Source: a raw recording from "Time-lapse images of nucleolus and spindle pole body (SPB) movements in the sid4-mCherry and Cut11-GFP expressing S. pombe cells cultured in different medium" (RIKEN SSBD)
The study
The authors filmed live cells grown in five media to ask how nutrients affect movements in the nucleus. The media are YEA with 3% glucose (taken here as the reference), YEA with 0.04% glucose, YEA with 3% glucose and NH4Cl, EMM and EMMG. Each medium was imaged on a single day.

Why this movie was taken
It is one of several fields recorded in low-glucose YEA (0.04%), and was not chosen for any event. Grey is Cut11-GFP, marking the nuclear envelope; cell bodies show only as faint background. There is no red channel, so the nucleolus and spindle pole body named in the archive title have no marker of their own. Spinning-disk stacks were taken every 30 s from 0 to 30 min (61 time points); 2 wholly black frames are missing files. Each frame is a maximum projection of 41 planes 0.2 µm apart, lightly smoothed, so depth is lost and envelopes can look like mottled discs. Contrast is fixed, with no bleaching or drift correction. Scale 0.16 µm per pixel, field about 82 µm wide. No stimulus is recorded; temperature and time in the medium are unknown.

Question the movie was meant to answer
How, if at all, do the position, shape and brightness of the labelled nuclei change over 30 min in low glucose?

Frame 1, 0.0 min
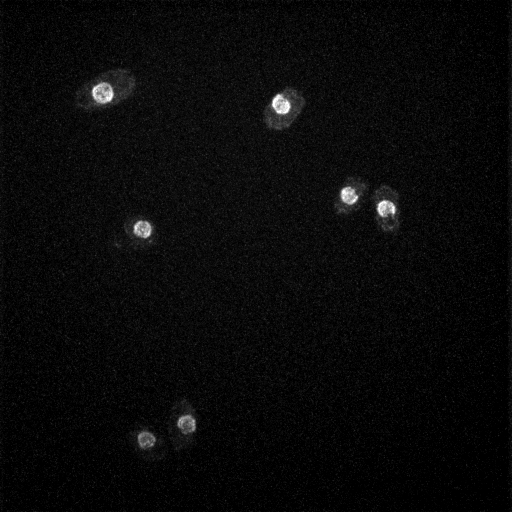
Each of these seven fission yeast cells carries a single nucleus, outlined by Cut11-GFP, a transmembrane nucleoporin that helps anchor nuclear pore complexes. In other work, Cut11 also gathers at the spindle pole bodies in mitosis, which is closed in this yeast: the envelope stretches and splits without breaking down. In interphase, microtubule bundles attached to the envelope push against the cell ends, jostling the nucleus and keeping it near the middle. Because dynamic microtubules and motors consume GTP and ATP, low glucose could alter these movements, and the film will follow nuclear position, shape and Cut11 signal over 30 min.

All seven cells are probably in interphase: their nuclei are compact, nearly round and about 3 µm across, with no elongated or paired daughters. The mottled surfaces suggest unevenly distributed pores, though projection merges the top and bottom of each envelope. Most cells look short, roughly 7–10 µm, as expected for poor nutrition, but the faint outlines make this tentative. Several nuclei sit off-centre, notably in the two uppermost cells, so centring may be weak there. The right-hand cell of the close pair has a faint loop beside its nucleus, perhaps endomembrane around a vacuole or an envelope extension. Cut11 signal is weakest in the lowest pair; one frame cannot show whether that reflects expression or prior bleaching.

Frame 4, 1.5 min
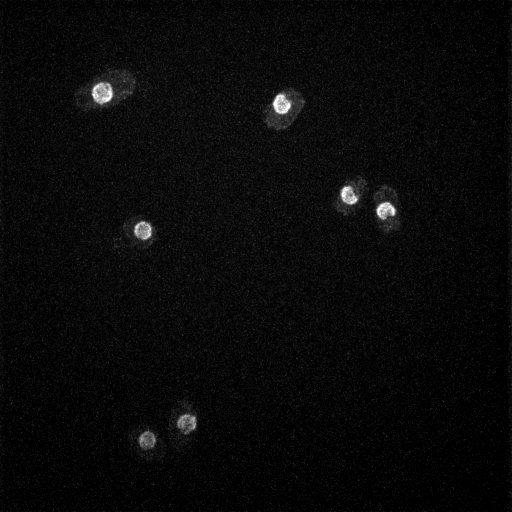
The nuclear envelopes carry Cut11 unevenly and change outline within a minute, while the nuclei hardly travel. The upper isolated cell's nucleus is nearly round at 0.5 min, then notched at 1.0–1.5 min on the side facing one end of its cell, not the side with most cytoplasm. Both nuclei of the close pair keep a Cut11-poor gap, each in the same place: the left-hand one toward its neighbour, the right-hand one toward an end of its cell. An organelle or microtubules could dent the envelope there, but a pore-poor patch would look the same in projection. In other work, pores are sparser over the nucleolus (PMC8967992), which is unlabelled here, as are organelles and microtubules.

The upper-left nucleus briefly draws out a blunt Cut11-rich corner at 0.5 min and is round again by 1.0 min. In the right-hand cell of the pair, the faint loop beside the gap fades by 1.0 min as the nucleus shifts about 0.3 µm toward it by 1.5 min, so the loop was probably short-lived or mobile membrane. No nucleus shows mitosis. Cut11 signal has no clear trend, and the lowest pair remains dimmest.

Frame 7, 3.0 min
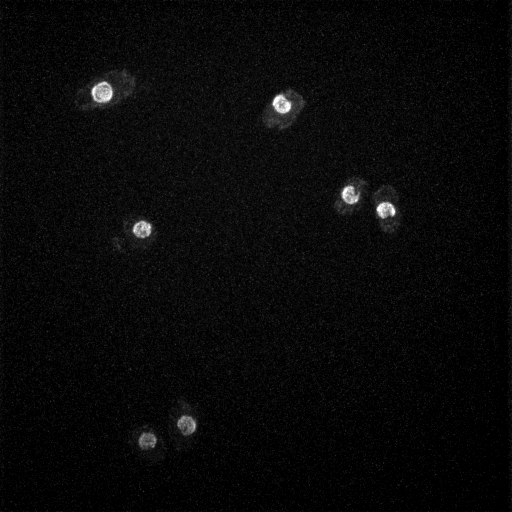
The nuclear envelope of the isolated cell nearest the close pair changes shape within a minute without recovering a round outline. Its notch is sharpest at 2.0 min and opens into a flat facet by 3.0 min, but that margin still lies about 0.3 µm inside the rest of the outline and stays poor in Cut11. The nucleus stays almost in place throughout. A vacuole or microtubule push on a flexible envelope could do this; so could a slight turn of a nucleus with a pore-poor patch.

In the close pair's left-hand cell, the Cut11-lined margin hooks around the gap toward the neighbour. The hook follows the nucleus's round outline, so the envelope may continue across the gap with few pores, perhaps over the nucleolus, although a cup-shaped dent remains possible. The right-hand cell's end-facing gap also persists. In the lowest pair, the right-hand nucleus becomes less angular and shifts about 0.3 µm, with its side toward its partner weak in Cut11. No nucleus elongates or divides, and Cut11 signal shows no clear trend over these minutes.

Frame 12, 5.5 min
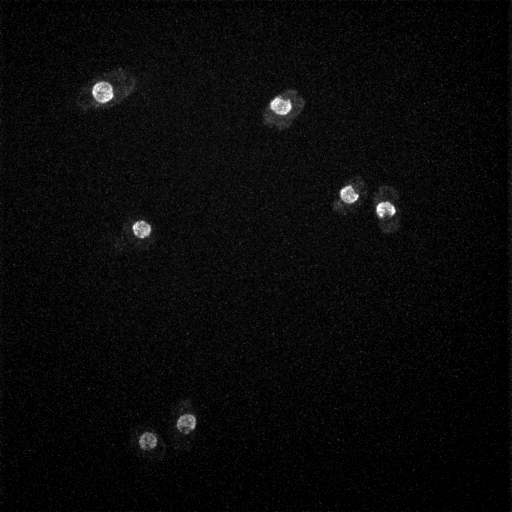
The isolated cell's nuclear envelope keeps changing shape around its Cut11-poor side. The nucleus bulges at 3.5 min, is an oval with a pointed end by 4.5 min, and has a clear notch at 5.0–5.5 min, while its centre shifts only about 0.3 µm. The Cut11-poor side also moves some 20–30° round the nuclear margin from where it lay at the start. A nucleus turning slightly would carry such a patch with it; changing microtubule or vacuole forces could move a dent in the same way, and both could act together.

In the close pair, the left-hand nucleus's hooked gap narrows at 5.0 min and opens again at 5.5 min, while the right-hand nucleus's gap stays. These gaps keep to one side of each nucleus, which fits a fixed feature such as a pore-poor region or a neighbouring organelle better than brief pushes. In the lowest pair, the right-hand nucleus drifts about 0.3 µm and opens a Cut11-poor gap toward its partner by 5.5 min.

Beside the middle-left cell, a faint patch brightens at 3.5–4.5 min and fades by 5.0 min. It may lie outside the cell, so its identity is unclear. No nucleus enters a recognisable mitosis.

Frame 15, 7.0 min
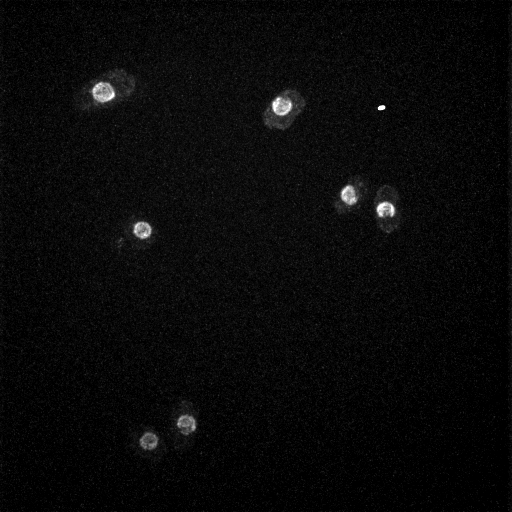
The isolated cell's nuclear envelope partly smooths out, but its Cut11-poor side remains. The notch is still deep at 6.0 min, then eases to roughly 0.25 µm by 6.5–7.0 min, giving a nearly round nucleus with a gap on its usual side and a shift of only about 0.1 µm. An eased load on an elastic envelope would fit the change in depth; a pore-poor region would fit the gap that stays.

The close pair diverge. The left-hand nucleus loses most of its gap at 6.0–6.5 min, then narrows into an oval with one flattened side at 7.0 min, so a patch there may be turning in and out of profile. The right-hand nucleus keeps its end-facing notch between two Cut11-rich lobes.

The upper-left nucleus, the largest and roundest, draws out a blunt Cut11-lined corner at 6.5–7.0 min, on the same side as at 0.5 min; a microtubule pull or push on the envelope is possible but unlabelled. The lowest pair's right-hand nucleus keeps its gap toward its partner. None divides. Cut11 signal has dropped to about 94% of its starting level in all seven nuclei, a parallel decline expected from bleaching.

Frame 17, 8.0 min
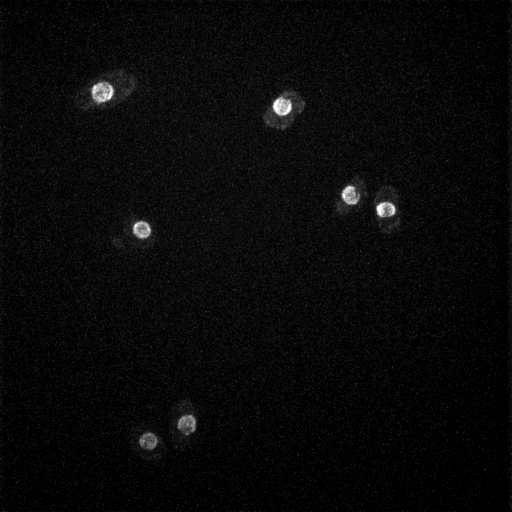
The close pair's nuclear envelopes swap behaviour: the gap becomes less marked in the right-hand nucleus while it reopens in the left-hand one. In the right-hand nucleus, the notch between two Cut11-rich lobes is shallower at 7.5–8.0 min, leaving a broad oval, but that margin still lies about 0.3 µm inside the outline and carries only about half the Cut11 of the rest. Whatever marks this side has therefore not gone.

The left-hand nucleus has an opening toward its neighbour by 7.5 min. At 8.0 min it is rounder, with its margin hooked as a thin Cut11-lined edge around a narrow gap, and has shifted about 0.2 µm. The thin edge nearly completes the circle, which favours envelope with few pores over a full indentation. The return to the same side fits a lasting patch or neighbouring organelle moving in and out of profile.

In the lowest pair, the right-hand nucleus shows a weak region toward its partner, with a small Cut11 spot at its outer edge at 8.0 min, again as if a pore-poor part of the envelope bulged there. None enters mitosis, and Cut11 continues its slow shared decline.

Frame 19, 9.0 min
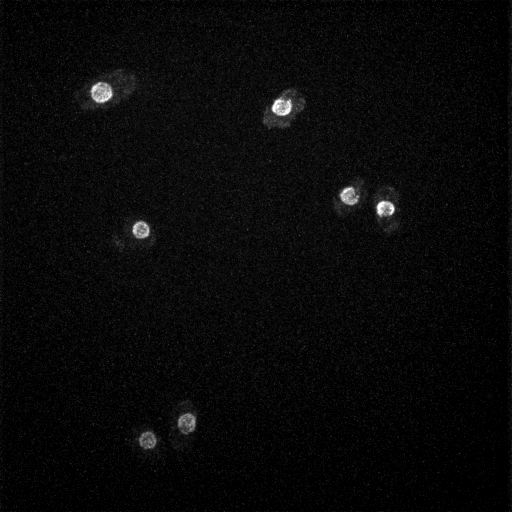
The isolated cell's nuclear envelope shows its notch again on the usual end-facing side, without travelling. At 8.5 min the notch is clear, and by 9.0 min a Cut11-lined edge hooks around a gap, but its depth, about 0.2 µm, has hardly changed since 7.5 min. This is therefore better read as a lasting Cut11-poor side seen at slightly different angles than as a new dent. A pore-poor region, a neighbouring organelle or both could maintain it.

In the close pair, the left-hand nucleus keeps its gap toward its neighbour. The right-hand nucleus's notch deepens sharply between two lobes at 8.5 min, then the nucleus becomes more compact at 9.0 min. That rapid change in outline suggests that, on this nucleus, real deformation is added to the uneven Cut11.

Several nuclei shift about 0.1–0.15 µm the same way, which probably includes stage drift. None enters mitosis, and Cut11 continues its slow shared decline, now about 7% below the start.

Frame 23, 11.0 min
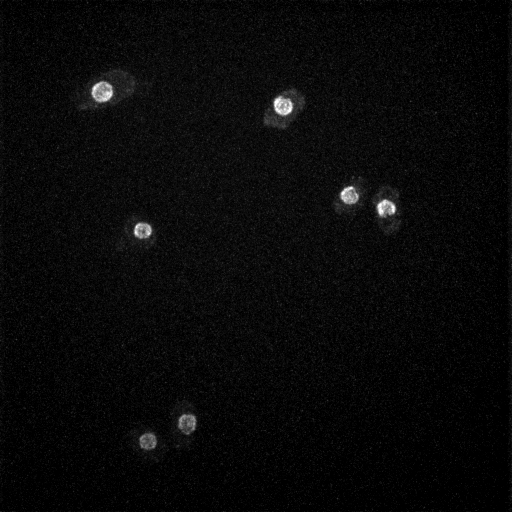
The isolated cell's nuclear envelope rounds up briefly and then shows its gap again. The notch is visible at 9.5 min, the nucleus is a narrower oval at 10.0 min, and the outline is close to round at 10.5 min. By 11.0 min the Cut11-poor notch is back on its usual side, with the nucleus only about 0.25 µm from where it began. An elastic envelope relaxing under an intermittent load could explain the brief rounding, as could a small turn of the nucleus that takes a lasting patch out of profile.

In the close pair, the right-hand nucleus keeps its notch between two lobes, deepest at 10.0–10.5 min. The left-hand nucleus becomes more compact and its gap mostly closes by 11.0 min. In the lowest pair, the right-hand nucleus has a broad weak region toward its partner at 10.5 min, with a faint outline completing the nucleus, and looks round at 11.0 min.

The middle-left nucleus flattens slightly by 11.0 min and shifts about 0.3 µm, while the faint patch beside its cell fades; nothing shows that the two are linked. None enters mitosis, and Cut11 is about 8% below its start in the seven nuclei on average.

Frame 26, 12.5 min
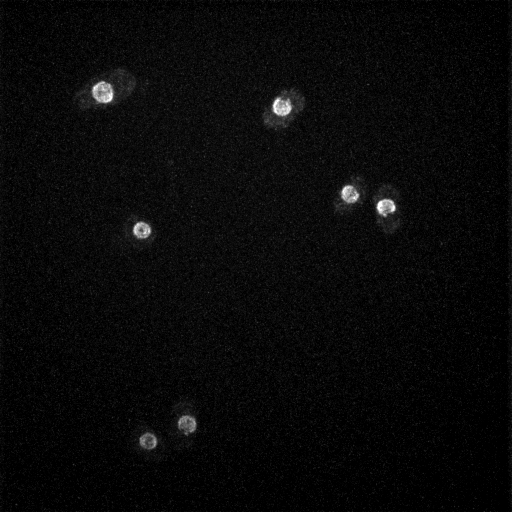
The isolated cell's nuclear envelope stays gapped on its end-facing side. The notch is clear at 12.0 min and by 12.5 min is a broader, flatter gap that is at least as deep, about 0.3 µm, while the nucleus shifts by a similar amount. The same side has been involved since the start, which favours something that stays there, such as a pore-poor region over the nucleolus, an organelle or a microtubule attachment, over random flexing.

In the close pair, the right-hand nucleus fills part of its notch at 12.0 min and has a small Cut11-positive projection there at 12.5 min, and the left-hand nucleus becomes a smoother oval. The middle-left nucleus rounds up from its flattened shape.

The upper-left nucleus becomes slightly angular where Cut11 brightens at its margin at 12.0 min. In other work Cut11 gathers at spindle poles in mitosis, but one brief focus without elongation or division is not evidence of it; a pore cluster would look similar. Cut11 remains about 8% below its start, with no faster loss in any one cell.

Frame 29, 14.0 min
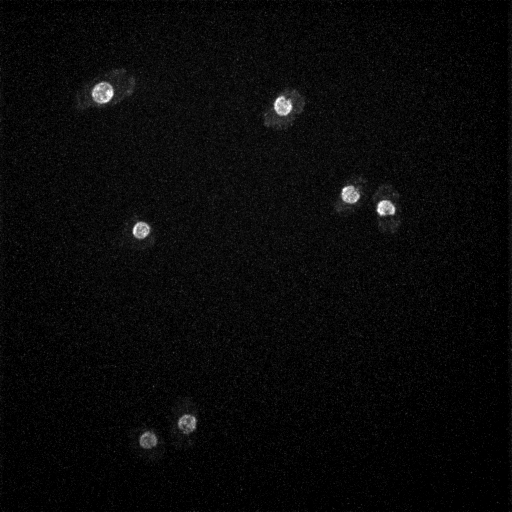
The isolated cell's nuclear envelope rounds up at 13.5 min and shows its end-facing gap again by 14.0 min, while the nucleus shifts only about 0.2 µm. The change takes one 30 s interval, so faster cycles may be missed. An intermittent push on an elastic envelope could act this fast, but a small rotation could also bring a lasting Cut11-poor patch back into profile that quickly.

In the close pair, the right-hand nucleus re-forms its notch at 13.0–13.5 min and by 14.0 min is arched between two Cut11-rich lobes, as before. The left-hand nucleus is notched toward its neighbour at 13.0–13.5 min and compact by 14.0 min. In the lowest pair, the right-hand nucleus looks round at 13.0–14.0 min, its gap hardly visible.

The upper-left nucleus becomes rounder without elongating, so its earlier Cut11 focus did not herald division. The other nuclei barely move, and Cut11 keeps its slow shared decline.

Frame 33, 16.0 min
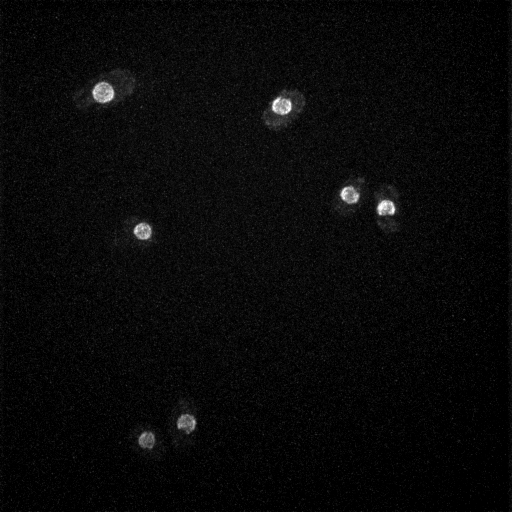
The isolated cell's nuclear envelope keeps its gap through this interval. The notch deepens to about 0.3 µm at 14.5–15.5 min and has eased only slightly at 16.0 min, when the nucleus is a slightly broad oval about 0.2 µm from its earlier position. So this side does not round up between 14.0 and 16.0 min, and a lasting cause, a pore-poor region or resident organelle, fits better than a brief push.

In the close pair, the right-hand nucleus stays arched between two Cut11-rich lobes throughout. In the lowest pair, the right-hand nucleus, round at 14.0 min, again has a weak region toward its partner with a faint projection at 15.0–16.0 min, so a Cut11-poor side is not confined to the brighter cells.

The lowest-left nucleus, displaced about 0.3 µm from its starting place for several minutes, moves back to within 0.2 µm of it by 15.0–16.0 min, while the middle-left nucleus shifts about 0.3 µm the opposite way. Stage drift cannot explain both, so these are probably movements within each cell. None enters mitosis, and Cut11 is about 10% below its start.

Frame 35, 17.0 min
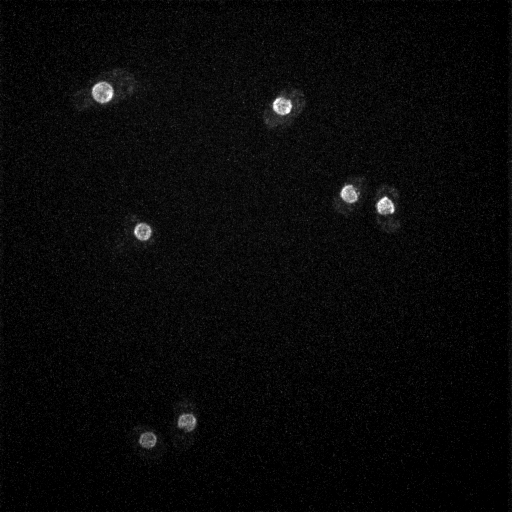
The nuclear envelope of the right-hand cell in the close pair changes from an arch into a wedge. At 16.0 min its nucleus is rounded on one side, with two Cut11-rich lobes flanking the notch on the other. By 17.0 min, with the 16.5 min time point missing, the notch has mostly filled and the opposite margin has drawn into a blunt point along the cell's long axis, with the nucleus shifted about 0.3 µm that way. Shift and point share a direction, so a local force may be acting there, perhaps through microtubules attached at the spindle pole body. In other work, envelope fluctuations are strongest near that body (PMC6829894), but it is unlabelled here, and rotation bringing an existing corner into profile remains possible.

In the left-hand cell of the pair, the nucleus stays oval with a small gap facing its neighbour. The lowest pair's right-hand nucleus keeps its weak side, and the left-hand one moves off again by about 0.2 µm. The isolated cell's nucleus is rounded apart from its usual shallow gap. None elongates or divides, and Cut11 stays about 10% below its start.

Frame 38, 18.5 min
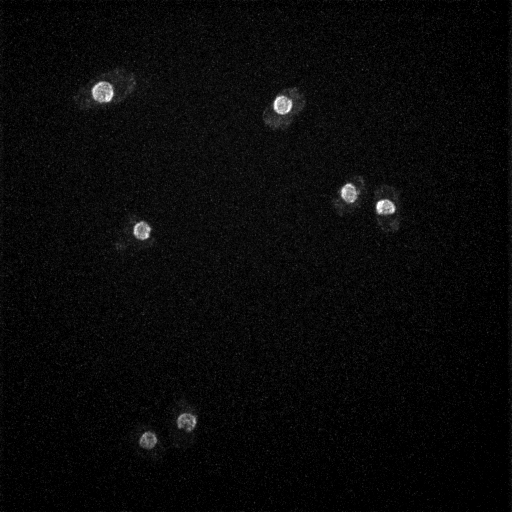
In the right-hand cell of the close pair, the nuclear envelope loses its pointed tip and flattens on the opposite side. The tip seen at 17.0 min is rounded off by 17.5 min. By 18.5 min the nucleus is a broad dome with a straight, Cut11-lined base where the notch used to be, and its centre has moved back by about 0.2 µm. If a microtubule force made the tip, it was brief and the envelope recoiled within 30 s, as expected of the elastic response seen in other work on this yeast (PMC6829894). The flat base suggests a real, broad deformation, perhaps by a vacuole, since Cut11 lines it; a turning nucleus could still explain part of this.

The lowest pair's right-hand nucleus fills out at 17.5 min but has a clear gap toward its partner again by 18.5 min. The middle-left nucleus becomes slightly angular. The left-hand nucleus of the close pair is a smoother oval. The isolated cell's gap becomes shallow and its nucleus is nearly round at 18.5 min. None divides, and Cut11 stays about 10% below its start.

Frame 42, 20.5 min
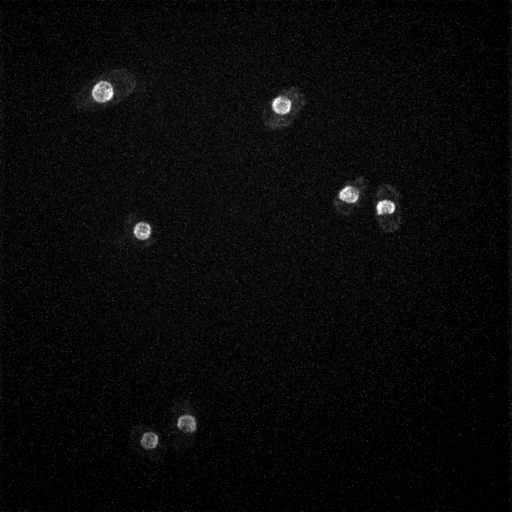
The nuclear envelope of the lowest pair's right-hand cell shows its widest gap so far. Its Cut11-poor side toward its partner is open by 19.0 min and broadest at 19.5–20.0 min, leaving the bright envelope as an arch over a faint lobe; it is still open at 20.5 min, after a shift of about 0.3 µm. A faint outline over the lobe suggests envelope with few pores, perhaps over the nucleolus, more than a simple inward dent. The lowest-left nucleus moves about 0.25 µm and is now roughly 0.6 µm from its start.

The close pair's right-hand nucleus changes from a flat to a concave base by 19.5 min, and a Cut11-rich corner still projects beside the gap at 20.5 min, while the nucleus hardly moves. The left-hand nucleus changes from an oval to nearly round by 19.5–20.0 min, then broadens across its former long axis with a blunt corner at 20.5 min: either the envelope is deforming or an asymmetric nucleus is turning.

The isolated cell's nucleus has stayed nearly round since 18.5 min, so its gap varies without a steady rhythm. None divides, and Cut11 keeps its slow shared decline.

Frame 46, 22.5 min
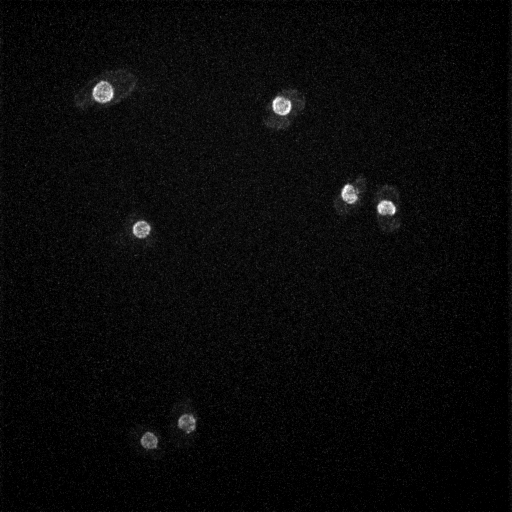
The nuclear envelope of the close pair's left-hand cell rounds up and then opens its gap toward its neighbour. Its broad nucleus loses its blunt corner by 21.5 min; by 22.5 min it is an oval along the cell's long axis, with little net travel. Faint signal lies outside the bright margin in the gap at 22.0–22.5 min, which fits an envelope that continues there with few pores, though a membrane or organelle against it is also possible. Because the nucleus's long axis swings round too, turning of an already asymmetric nucleus may bring the patch into view.

The right-hand nucleus loses its projecting corner and becomes a dome whose base fills at 21.5–22.0 min and is shallowly notched at 22.5 min. The isolated cell's nucleus, nearly round since 18.5 min, is notched on its usual side at 22.0 min and shallower at 22.5 min. The middle-left nucleus is angular at 21.0 min and round by 22.0 min, while the lowest pair's right-hand nucleus fills much of its wide gap. These changes are not synchronised, suggesting causes within each cell. The upper-left nucleus stays nearly round. None divides, and Cut11 is about 12% below its start.

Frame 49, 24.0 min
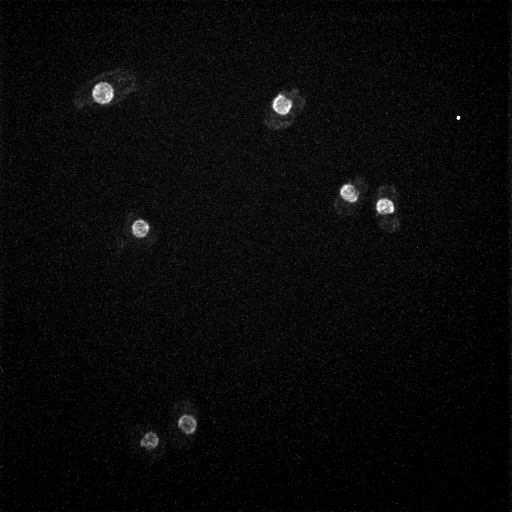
The nuclear envelope of the isolated cell nearest the close pair keeps the gap that reappeared at 22.0 min. It is a clear notch at 23.0–23.5 min, and by 24.0 min has become a flattened facet of similar depth beside a small Cut11-lined point, with almost no travel. The side is the usual one, which favours a lasting cause there: a pore-poor region, a resident organelle or both. Cut11-rich envelope framing the notch suggests some true indentation in this nucleus.

In the close pair, the left-hand nucleus has a distinct gap toward its neighbour at 23.0 min and becomes a compact, tilted oval with the gap narrowed by 24.0 min. The right-hand nucleus keeps its dome and flattened base.

The lowest pair's left-hand nucleus, round until 23.5 min, is angular with an indented margin at 24.0 min. This is a single frame, so the change is tentative. Its neighbour loses its projection and rounds up. None divides, and Cut11 remains about 12% below its start.

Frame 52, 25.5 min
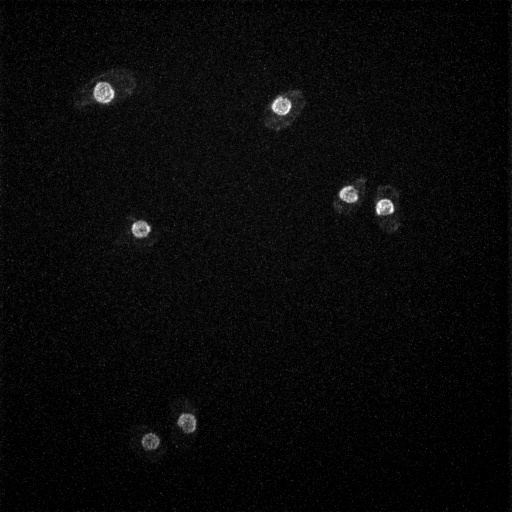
The nuclear envelope of the isolated cell rounds up, with its flattened facet shallower at 24.5 min and the outline nearly round at 25.5 min, about 0.2 µm from where it was. At 25.0 min a thin Cut11-positive line about 1 µm long projects from its end-facing margin into the cytoplasm. It is gone at 25.5 min, so it may be a short-lived membrane tubule drawn from the envelope, perhaps along a microtubule; one frame cannot establish that.

In the close pair, the left-hand nucleus changes from a tilted oval to a rounder shape by 24.5 min. By 25.5 min it is broader and tapers toward its neighbour, its gap hardly indented but still weak in Cut11. The right-hand nucleus keeps its dome and nearly straight base throughout, steadier than its neighbour.

The lowest pair's left-hand nucleus still has an indented base at 24.5 min and is angular at 25.0 min, then round at 25.5 min, so its shape change lasts at least a minute. Its partner becomes slightly angular by 25.5 min. None divides, and Cut11 remains about 13% below its start.

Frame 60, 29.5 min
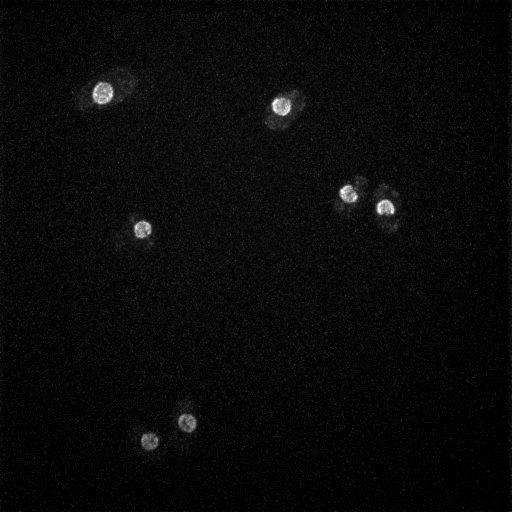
The isolated cell's nuclear envelope opens its end-facing gap again for about 3 min. A notch appears at 26.0 min; at 26.5 min the margin there is a straight, Cut11-lined edge, a true flattening; notches persist to 29.0 min, and the nucleus is nearly round at 29.5 min. The upper-left nucleus, usually round, draws out a blunt corner at 26.5–27.0 min and rounds up by 28.5 min. The lowest pair's right-hand nucleus has a wide weak region toward its partner at 26.5–28.5 min, filled by 29.5 min.

In the close pair, the right-hand nucleus stays a dome whose base is slightly concave at 28.5–29.5 min. The left-hand nucleus is nearly round at 26.0–28.0 min, then opens its gap toward its neighbour by 28.5–29.5 min. A faint rounded outline lies in the cytoplasm beyond it at 29.0–29.5 min, perhaps membrane around an organelle, but contact is unproven.

The middle-left nucleus shifts about 0.4 µm by 27.5 min. The lowest-left reaches almost 0.9 µm from its start at 28.0 min, then turns back. No nucleus has divided or crossed its cell. Cut11 is about 14% lower than at the start in all seven nuclei, as bleaching would produce. None of this can be attributed to low glucose from this field alone.

